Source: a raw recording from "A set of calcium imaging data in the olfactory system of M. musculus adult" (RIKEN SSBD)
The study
In vivo two-photon GCaMP imaging of sensory neurons, their axon terminals in olfactory bulb glomeruli, and mitral/tufted cells, comparing activity during nasal airflow (natural breathing, artificial sniffing or continuous flow) and during odors at several dilutions.

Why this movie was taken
It is one recording of many in the odor and airflow collection, not chosen for what it shows. A living, tracheotomized adult mouse is given benzaldehyde (1:100, from the file name) under artificial sniffing (one cycle per 0.6 s, inferred). GCaMP3, brighter when calcium rises, is in mitral/tufted cells; the signal is inferred to be from their dendrites in glomeruli. Both panels show the same 509 x 509 µm field, 1.99 µm per pixel. Left: fluorescence in gray. Right: dF/F against the 48-53 s mean; black no change, red +30%, yellow +80%, white +150% or more, blue -25%, cyan -50%. 88 frames, 0.429 s apart, cover 39.9-77.3 s of an 81 s recording. Stimulus times were not recorded; onset near 55 s is inferred from sampled trials of the series, and offset is not given. Each frame is a 3-frame running mean, with no motion or bleaching correction. Sniffs cannot be resolved; fast flicker or banding may be aliasing.

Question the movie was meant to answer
Does mitral/tufted calcium signal change around the odor period, and if so where, when and in which direction?

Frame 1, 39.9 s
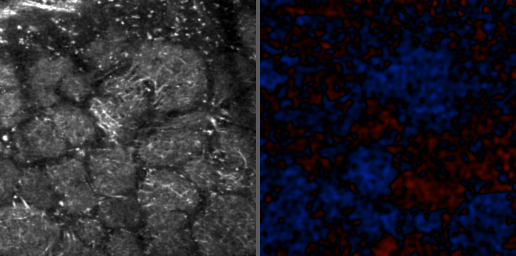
Mitral and tufted cells, the bulb's output neurons, send their apical dendrites into glomeruli, and the mouse's dendritic tufts fill the rounded territories here, most roughly 60 to 140 µm across, with fine bright processes inside and darker gaps between them. In mice generally, each glomerulus collects axons from sensory neurons expressing one odorant receptor. These axons release glutamate onto the tufts, while periglomerular and other local interneurons inhibit them, so a glomerulus can be driven up or down. GCaMP3 reports the resulting dendritic calcium. Airflow alone can also drive this circuit, because many sensory neurons respond to mechanical pressure as well as to odorants [PMC3027679, PMC7378796]. The experiment therefore asks how benzaldehyde changes activity already paced by artificial sniffing.

The odor has probably not yet arrived, and the network is in its ongoing, sniff-driven state. Calcium differs only by some 5–7% from the later 48–53 s reference, but some differences fill whole glomeruli: the round glomerulus below the centre and the large upper one lie slightly below it, while the glomerulus beside the round one lies slightly above. That suggests tufts sharing a glomerulus fluctuate together, through common input or dendritic coupling. Incompletely averaged sniff cycles or slow drift could also contribute, so none of this is yet an odor response.

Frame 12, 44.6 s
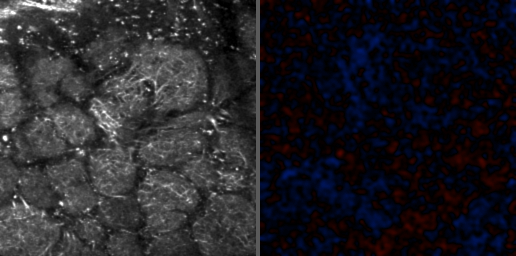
Mitral and tufted cells are still in their pre-odor, airflow-driven state, with small calcium fluctuations that pass through different glomeruli at different times. The deficit in the round glomerulus below the centre and the large upper one largely fades within a second. The slightly raised glomerulus beside the round one stays up for about as long and is near reference by 41.2 s. The small glomerulus just below that neighbour is raised by about 10% around 42.5–42.9 s, and the large lower-left one is weakly raised near 43.8 s; both have largely faded by the current frame.

Because these changes reverse within about a second and do not occur everywhere together, slow drift or bleaching alone now seems an unlikely explanation. Probably each glomerulus's tufts share fluctuating sensory input and local inhibition, although aliased sniff cycles could give a similar pattern, especially if glomeruli differ in their sniff phase. No lasting rise or suppression has developed, so this flicker is the background any benzaldehyde response must exceed.

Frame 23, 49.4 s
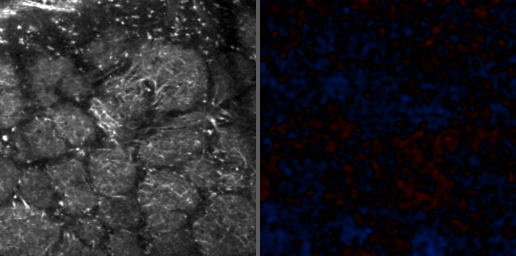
Mitral and tufted tufts show their clearest glomerulus-specific transients so far, still before the inferred odor onset. From 45.1 s the small glomerulus beneath the round one dips by about 5%, while its right-hand neighbour and one at the lower edge rise. The neighbour, the same small glomerulus that rose at 42.5–42.9 s, peaks near 45.9–46.3 s at roughly +10% and is near reference by 46.8 s, then falls about 7% below it at 48.5 s. The edge glomerulus, also near +10%, fades more slowly, over about another second.

Opposite changes in adjacent glomeruli argue against bleaching or a field-wide shift in focus. Each glomerulus probably receives its own mix of airflow-driven input and local inhibition. Neighbours could inhibit one another, but their timing does not show it, and aliased sniff phases remain possible, especially as so abrupt a fall suggests one or two bright frames.

By 49.4 s only weak deviations remain, though frames from 48 s belong to the reference, which partly favours that apparent calm. No sustained response has begun.

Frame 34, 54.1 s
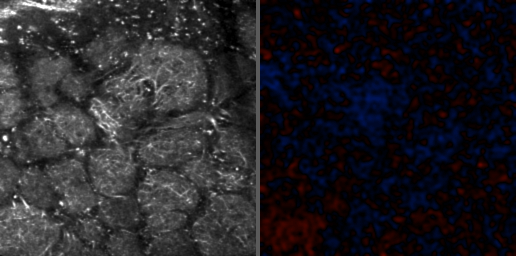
Mitral and tufted cells remain in their airflow-driven state, and no glomerulus has begun a sustained benzaldehyde response. Their tufts still fluctuate weakly, and at 51.9 s in opposite directions at once: the round glomerulus below the centre and the lower-edge one that rose earlier both dip, while the small glomerulus to the round one's lower right rises by about 6%, its third such transient, fading after 52.4 s. The round one is slightly raised by 52.8–53.2 s. The central tuft, above the round one, alternates, falling at 51.1 s, recovering, and falling again by about 4% at 54.1 s.

Averaging over the reference period centres these signals near zero but cannot create reversals between frames. They probably reflect changing airflow input and local inhibition, or sniff phases sampled unevenly.

The large lower-left glomerulus is raised by about 5% at 54.1 s, after lying below reference at 49.4 s. This is close to the inferred odor onset, but the same glomerulus rose as much near 43.8 s and weakly at 51.5 s, so only persistence or growth would distinguish a response from this background.

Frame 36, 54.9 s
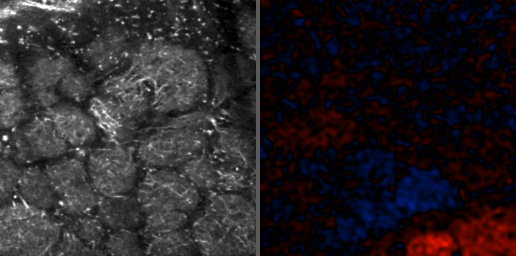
Mitral and tufted cells may now be starting their benzaldehyde response, with some glomeruli driven and adjacent ones lowered. At the lower edge, one glomerulus and the large lower-right one are barely above reference at 54.5 s, then reach about +20% and +10% by 54.9 s. Calcium falls by about 6% in the glomerulus just above them, across its whole outline, and more weakly in the round one below the centre and the small one between. The large lower-left glomerulus fades back, so its rise at 54.1 s was probably background.

Receptor-specific sensory input probably excites the rising tufts. The dips are already visible at 54.5 s, before the rises are clear, so they are unlikely to be inhibition driven by those tufts; they are also no larger than earlier pre-odor fluctuations and could be background. Timing fits the inferred onset, though the running mean blurs it by about a frame. The edge rise is about twice the largest pre-odor transient, and no earlier transient filled so large a glomerulus as the lower-right one to this extent, but persistence remains the test.

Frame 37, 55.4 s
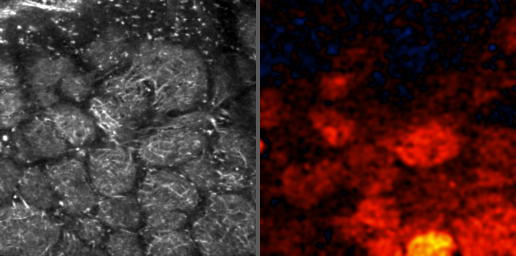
Mitral and tufted cells now show a strong response across many glomeruli, almost certainly to benzaldehyde. The lower-edge glomerulus, already rising at 54.9 s, climbs to about +65%, well beyond the earlier transients. Within the same frame calcium rises to about +25% in the oval glomerulus below the large upper one, the small one beneath the round glomerulus and the large lower-right one, and by roughly 10–25% in parts of the left-hand group. At 1:100, the odor probably drives receptors of differing affinity, with the edge glomerulus either more sensitive or more strongly driven.

The large upper glomerulus barely changes and the upper margin stays near or slightly below reference, so this is not a field-wide brightening. The weak rise between glomeruli may include out-of-focus dendritic signal.

The dips seen at 54.9 s have reversed: the small glomerulus is now clearly driven, and the deepest-dipping one is about 10% above reference. They were therefore not the start of lasting suppression; brief early inhibition or sniff-phase fluctuation remains possible.

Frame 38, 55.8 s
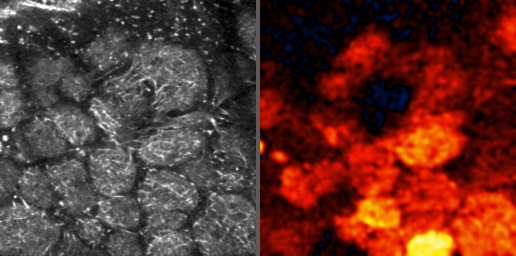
Mitral and tufted cells are recruited further into the benzaldehyde response, while one glomerulus holds back. The lower-edge glomerulus climbs to about +100%, the small one beneath the round glomerulus to about +55%, and the oval one to about +50%, its finer dendritic texture brightening within a sharp outline. The large lower-right glomerulus reaches about +40%; the glomerulus that dipped at 54.9 s, the round one and the one above the large upper glomerulus reach about +25%. The large upper glomerulus begins a weaker rise, so its earlier quiet was partly a delay. Probably receptors of lower affinity engage as odor builds up, though GCaMP3 and frame averaging also slow the apparent rise.

Calcium in the central tuft slips from a few percent above reference back to it, and slightly below in its core, while its neighbours climb. Lateral inhibition through interneurons is plausible, as is loss of airflow-driven input, but this tuft fluctuated similarly before odor, so lasting suppression is not yet shown. The large lower-left glomerulus rises only to about +15%, so recruitment remains selective.

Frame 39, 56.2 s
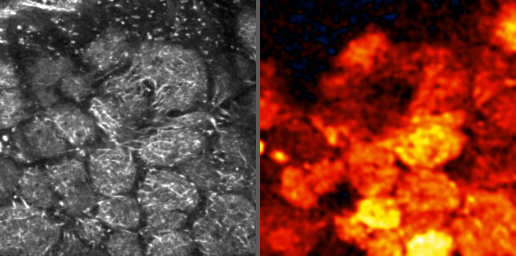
Mitral and tufted cells keep building the benzaldehyde response, but the most strongly driven glomeruli are no longer the fastest to rise. The lower-edge glomerulus levels off near +105% and the large lower-right one near +40%, while the oval one climbs from about +50% to +65% and the small one beneath the round glomerulus to nearly +80%. A glomerulus at the upper right margin joins them at about +65%. The levelling tufts are probably approaching a balance between sensory drive, inhibition and calcium removal; GCaMP3 saturation is a poor explanation, as the lower-right glomerulus stops at less than half the signal of the edge one.

Calcium in the central tuft has moved to about 10% above reference, so its dip at 55.8 s was brief and gives no support for lasting suppression. Out-of-focus signal from its rising neighbours could, however, mask some remaining inhibition. The large upper glomerulus strengthens only to about +25%, and the dim round glomerulus in the left-hand group reaches only about +15% beside more strongly driven neighbours, so the response is broad but still graded by glomerulus.

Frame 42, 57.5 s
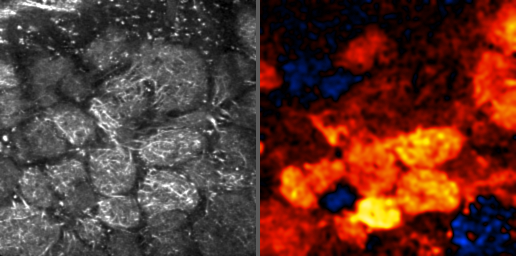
Mitral and tufted cells now split into transient, sustained and suppressed responders. Lower-edge tufts drop from about +105% to below +20% by 57.5 s, so their earlier levelling was approach to a peak. The large lower-right glomerulus falls from about +40% to roughly 5% below reference, while the large upper one loses most of its weaker rise. Meanwhile, the oval stays near +60%, the small glomerulus beneath the round one climbs further to about +85%, and the deepest-dipping glomerulus of 54.9 s climbs from about +45% to +55%.

That divergence argues against simple odor removal or a focus shift. Inhibition recruited through periglomerular or other interneurons probably curtails some tufts, though sensory adaptation or lost airflow-driven input could contribute; an undershoot below reference requires losing baseline activity too. A small tuft in the left-hand group falls to about −10%, after hardly rising. Dim upper-left glomeruli also fall, to about −5 to −7%, one of them after a brief rise to about +20%. This is the first suppression to deepen over successive frames, across whole glomeruli.

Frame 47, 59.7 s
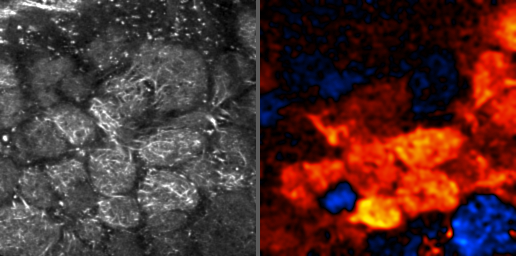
Mitral and tufted cells now settle into a slower phase: sustained excitation eases while suppression deepens. The small glomerulus beneath the round one slips from about +85% to +60%, the oval one from about +60% to +50%, and the left member of the left-hand group halves, from about +50% to +25%. Weaker responders lose more, with the one above the large upper glomerulus returning close to reference. Some tufts at the right margin instead hold or still rise, to about +30–40%. Sensory adaptation or gradually increasing inhibition probably contributes, and odor need not have ended.

Calcium in the large lower-right glomerulus sinks from about −5% to −12%, and in the small left-hand tuft from about −10% to −18%, filling their outlines. Persistence over several sniff cycles makes sniff-phase flicker unlikely. The left-hand tuft does so beside driven neighbours, whose out-of-focus signal would, if anything, hide suppression. Part of the large upper glomerulus and one at the left margin also dip slightly, while the dim upper-left suppression stops deepening, which argues against uniform bleaching. Whether interneurons inhibit these tufts or airflow-driven input drops remains unresolved without recording the sensory axons.

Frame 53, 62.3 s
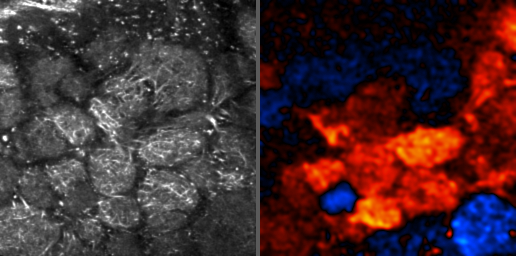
Mitral and tufted cells are losing excitation at different rates while weak suppression spreads to more glomeruli. Tufts in the oval glomerulus hold near +45–55%, with only small fluctuations, whereas the small one beneath the round glomerulus falls from about +60% to +45%. The left member of the left-hand group halves again to about +12%, while the small one beside it stays near +35%; tufts at the upper right margin fade further. These different decay rates suggest that sensory adaptation or local inhibition differs between glomeruli, and they give no clear sign that odor has ended.

Calcium in the large upper glomerulus drops gradually to about 4% below reference across most of its outline, and the dim upper-left suppression persists near −5 to −7%. The lower-edge glomerulus, once the strongest responder, loses the last of its rise and dips slightly below reference in places, so its early excitation gives way to a small undershoot. Inhibition outlasting or exceeding sensory drive is plausible. Slow bleaching could add to these weak deficits, but explains less well the −16% in the large lower-right glomerulus and −20% in the small left-hand tuft, which are still deepening slowly.

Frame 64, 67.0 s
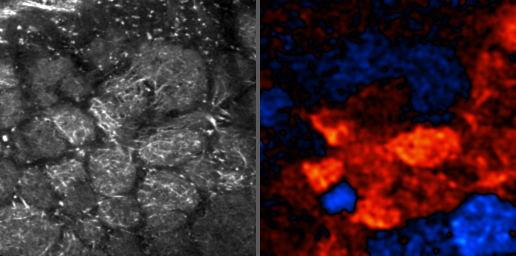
Mitral and tufted cells stay in the slow phase of the benzaldehyde response: excitation drains gradually while suppression persists. Tufts in the small glomerulus beneath the round one decline from about +45% to +30%, and the round glomerulus, the deepest-dipping one of 54.9 s and the upper right-margin tufts also weaken. Tufts in the oval glomerulus hold near +45–50% until about 66 s, then ease to roughly +35% at 67.0 s. In that same frame tufts at the lower edge, below the small suppressed one, rise from under +10% to about +15%; both steps are too recent to separate from flicker. Continuing sensory adaptation or sustained local inhibition would explain the uneven decay; no shared, abrupt fall marks odor removal.

Calcium in the large lower-right glomerulus levels off near −17%, and in the small left-hand tuft near −20 to −23%, as if reduced input or inhibition had reached a steady level. The lower-edge glomerulus sinks to about −7%, and a shallow deficit consolidates across the large upper one, while the dim upper-left glomeruli partly recover. Bleaching may contribute to the shallow deficits, but not to that recovery.

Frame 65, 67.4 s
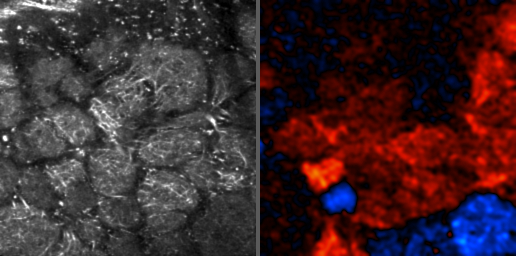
Mitral and tufted cells abruptly leave the slow phase, probably because benzaldehyde drive has just ended. In one frame, calcium falls from about +35% to +15% in the oval glomerulus and from about +30% to +10% in the small one beneath the round one, so the oval's step down at 67.0 s was probably the start of this drop.

Excitation is not lost everywhere. Tufts at the lower edge below the small suppressed one double to about +30%, the dim round glomerulus of the left-hand group, near reference since about 59 s, rises to about +12%, and tufts along the right margin rise slightly, to about +20–25%. Calcium in the large upper glomerulus returns to reference, while the glomerulus above it and a dim upper-left one cross to a few percent above. Release from inhibition or returning airflow-driven input could explain these rises, and so quick a recovery argues against bleaching as the main cause of the earlier deficits.

The large lower-right glomerulus stays near −18% and the small suppressed tuft near −23%, and one driven left-hand neighbour holds near +35%, so recovery is glomerulus-specific. Later frames must confirm offset.

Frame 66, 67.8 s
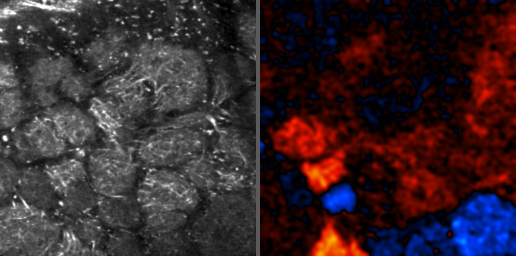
Mitral and tufted cells now show what look like off-responses: most sustained excitation keeps collapsing while calcium climbs in selected glomeruli. The oval glomerulus drops from about +15% to +10%, and the round glomerulus and the small one beneath it reach reference, which strengthens the case that benzaldehyde drive has ended.

Against that fall, tufts at the lower edge below the small suppressed one rise from about +30% to nearly +50%, and the dim round left-hand glomerulus climbs from about +12% to +22% across its whole outline. The glomerulus above the large upper one also reaches about +10%. Release from inhibition, or airflow-driven input returning to tufts that the odor had restrained, could produce this rebound; a sniff-phase peak remains possible until it persists. Tufts along the right margin fall back to about +15%.

The large lower-right glomerulus stays near −17% and the small suppressed tuft near −24%, so whatever holds them down outlasts the main excitation.

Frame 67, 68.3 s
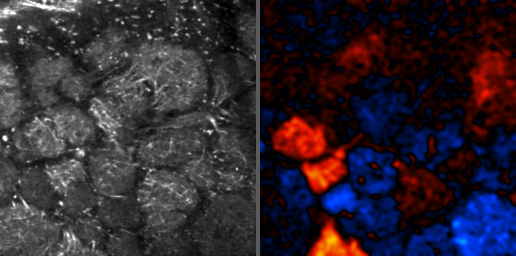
Mitral and tufted cells that benzaldehyde had excited now drop below their pre-odor calcium, while the off-responding tufts stay high. The oval glomerulus swings from about +10% to −6%, and the round one and the small one beneath it go from near reference to about −8%. Right-margin tufts that were driven throughout odor fall from about +13% to −10%, and the central tuft dips to about −5%. The deepest-dipping glomerulus of 54.9 s keeps a faint excess. This undershoot probably means lost odor drive combined with inhibition or sensory adaptation that outlasts it, leaving less airflow-driven input, although one frame could still be a sniff-phase trough.

The lower-edge off-responding tufts hold near +50%, and the left-hand glomeruli stay raised with sharp outlines: the dim round one near +26%, and the small one, driven during odor, still near +37%. This strengthens the off-response reading and argues against a field-wide dimming. Tufts near the upper right margin remain at about +15%, and the glomerulus above the large upper one at about +12%. The large lower-right glomerulus and the small suppressed tuft remain well below reference.

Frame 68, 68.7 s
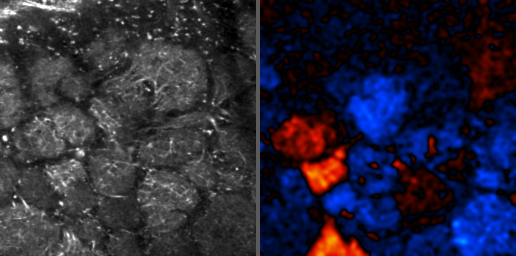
Mitral and tufted cells in the central tuft now lose calcium sharply, joining the post-odor undershoot. The tuft falls from about −5% to −21% across its whole outline, far deeper than its pre-odor dips, while the large upper glomerulus beside it slips only slightly below reference. Tufts at the right margin reach about −20% and a left-margin glomerulus about −11%. Lingering inhibition or reduced airflow-driven input could lower these tufts selectively. The central tuft also fluctuated before odor, though by less than 5%, so a sniff-phase trough remains possible unless the deficit lasts.

The oval glomerulus, the round one and the small one beneath it stay about 10% below reference, so their undershoot was more than a one-frame trough.

The off-responses are separating. Lower-edge tufts hold near +45% and the small left-hand glomerulus strengthens slightly to about +40%, but the dim round one above it eases to about +16%, the upper-right tufts weaken to under +10%, and the rise above the large upper glomerulus is gone. Rebound drive therefore probably decays at different rates. The small suppressed tuft recovers only slightly; the large lower-right glomerulus barely changes.

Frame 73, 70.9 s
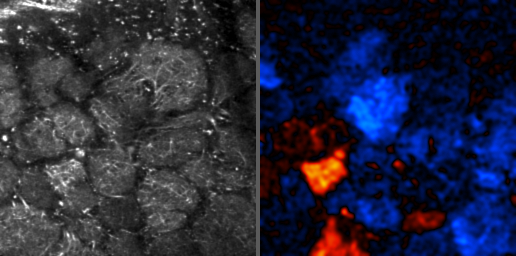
Mitral and tufted tufts in the central glomerulus are now held in lasting post-odor suppression. Their calcium deepens from about −21% to −26% by 69.6 s, then stays at −25 to −28% across the whole outline, which makes the sniff-phase trough suggested at 68.7 s unlikely. Inhibition arriving after odor, perhaps driven by off-responding cells, or a loss of airflow-driven input could hold it down. Almost as deep a deficit, near −20%, holds in a left-margin glomerulus and in right-margin tufts, and the glomerulus above the large upper one settles near −13%.

The off-responses now diverge. The small left-hand glomerulus strengthens to about +50%, above its odor-period level, while the lower-edge tufts ease to about +28% and the dim round one fades to about +5%. The small suppressed tuft recovers from about −22% to −8%, and the large lower-right glomerulus only from about −17% to −13%, as though odor-period suppression is lifting.

A late rise, to about +15% by 70.9 s, fills only the lower lobe of the deepest-dipping glomerulus of 54.9 s, while the rest returns to reference. That lobe is almost certainly a separate glomerulus: it is the small one whose tufts fluctuated independently before odor and lost their excitation by 57.5 s while the larger part stayed driven.

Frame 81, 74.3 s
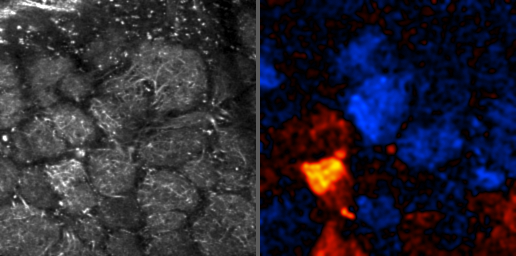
Mitral and tufted cells in the large lower-right glomerulus escape their long suppression and begin to rebound, 5–6 s after benzaldehyde probably ended. Their calcium climbs from about −13% to reference by 73.0 s, with the part near the right margin leading: it rises fastest between 70.9 and 71.7 s and reaches about +10% by 74.3 s, while the part farther inside is only just back at reference. Late release from inhibition or returning airflow-driven input could explain this; rebound firing is another possibility. The uneven advance may mean that two glomeruli adjoin there. This reversal rules out bleaching as the main cause of the earlier deficit.

The small suppressed left-hand tuft does the same slightly earlier, crossing reference by 72.6 s and reaching about +13%. Both of the clearest odor-suppressed tufts therefore overshoot. The small left-hand glomerulus just above it strengthens further, to about +60–65%, whereas the lower-edge off-response and the lower-lobe rise fade. Central-tuft suppression eases from about −26% to −18%, and the oval glomerulus stays near −12 to −14%. Recovery is glomerulus-specific, with no shared return to the pre-odor state.

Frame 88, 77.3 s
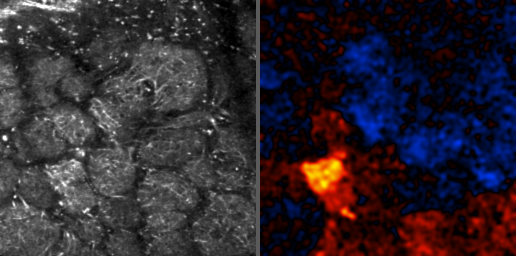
Mitral and tufted cells are still not back to their pre-odor state about 10 s after benzaldehyde probably ended, because late rebound and lingering suppression continue in different glomeruli. The large lower-right glomerulus rebounds further, to about +17% by 76.4 s, or +25% in the part near the right margin, then eases to about half that. The small left-hand tuft that odor suppressed reaches about +20%. The lower-lobe tufts also climb again, to about +15%, so the fading noted at 74.3 s was only temporary, and the lower-edge glomerulus, the first to respond to odor, rises late to nearly +20%.

Calcium in the small left-hand glomerulus peaks near +73% at 75.2 s and settles near +63%. The lower-edge off-response drains to about +12%. The small glomerulus beneath the round one loses its undershoot, while the oval one and a right-margin tuft stay about 10–17% low. Central-tuft suppression is about −16% until 76.9 s, then shrinks to about −9% in one frame, too late to confirm recovery.

Such slow, divergent recovery probably reflects glomerulus-specific inhibition and airflow-driven input, although slow ongoing fluctuation could contribute to these late rises.

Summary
Mitral and tufted cells receive odor- and airflow-driven sensory input on their dendritic tufts in glomeruli, where local interneurons can restrain them. Before odor, glomerulus-specific fluctuations of up to about 10% came and went. Calcium was clearly rising at 54.9 s, and by 55.4 s many glomeruli were excited. The lower-edge glomerulus reached about +105% at 56.2 s, then fell below +20% by 57.5 s, while the oval one and the small one beneath the round one stayed excited.

From 57.5 s the large lower-right glomerulus and a small left-hand tuft sank below reference, slowly reaching about −17% and −20 to −23%. Excitation drained unevenly until about 67 s, then collapsed, probably at odor offset. By 68.3 s several excited glomeruli lay below reference while some tufts weak or quiet late in odor rose. The small left-hand glomerulus, driven during odor, did not fall at all and later climbed to about +73%. The central tuft fell to −25 to −28%, and the odor-suppressed tufts rebounded from about 73 s. At 77.3 s the circuit had not returned to its pre-odor state. Differing sensory input and inhibition probably shape these time courses.

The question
Yes: calcium changes around the inferred odor period, in both directions and by glomerulus. Excitation is broad at 55.4 s and exceeds all pre-odor fluctuations; at 59.7 s it coexists with suppression filling the large lower-right glomerulus and the small left-hand tuft. The 68.3 s frame shows undershoot beside new excitation, and 77.3 s shows persistent, mixed aftereffects.

A second benzaldehyde recording of the same field gives nearly the same map in every phase, with the same first rise at 54.9 s, collapse from 67.4 s, suppressed tufts and central-tuft aftereffect, so these are stimulus-locked responses and not chance fluctuations. The movie answers clearly where, when and in which direction calcium changed, but only partly that benzaldehyde caused it: valve times were not recorded, and neither recording is an air-only control. It cannot separate inhibition from lost sensory drive, nor resolve sniff-locked timing. Image drift is negligible and the glomerulus-free upper margin stays within a few percent of reference, so drift or bleaching can affect only the shallowest deficits.

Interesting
1. Odor-suppressed tufts later rebound. The lower-right glomerulus goes from about −18% to +17% by 76.4 s, and the small suppressed tuft from about −24% to +21%. Both overshoot again in the second recording, less strongly. This could be release from inhibition or returning airflow-driven input. In other mice, odor suppression of mitral and tufted cells persisted when presynaptic GABA-B inhibition of sensory axons was blocked [PMC8578712], which favours postsynaptic inhibition or reduced sensory firing. Imaging sensory axons in the same glomeruli, and blocking GABA-A receptors locally, would separate these.

2. Some tufts that are weak or near reference late in odor rise when the main excitation collapses, notably the lower-edge off-responders (about +50% at 68.3 s) and the dim round left-hand glomerulus (about +26%). Off-responses are likely: in the mouse bulb, some juxtaglomerular neurons and a few glomerular regions respond to odor offset, following it when odor duration changes [PMC3578271]. A flow change at valve switching could, however, drive pressure-sensitive neurons. Varying odor duration and switching blank air at matched flow would test this.

3. The first strong responder is also transient, losing most of its excitation within about 1.3 s while others stay high, again in both recordings. High-affinity input might recruit strong inhibition, or its sensory neurons might adapt; I am unsure. A dilution series with paired imaging would help. Shortened signals in the axons would not by themselves prove adaptation, because GABA-B presynaptic inhibition also lowers axon-terminal calcium [PMC8578712], so the test needs that block or recordings from the sensory neurons in the nose.

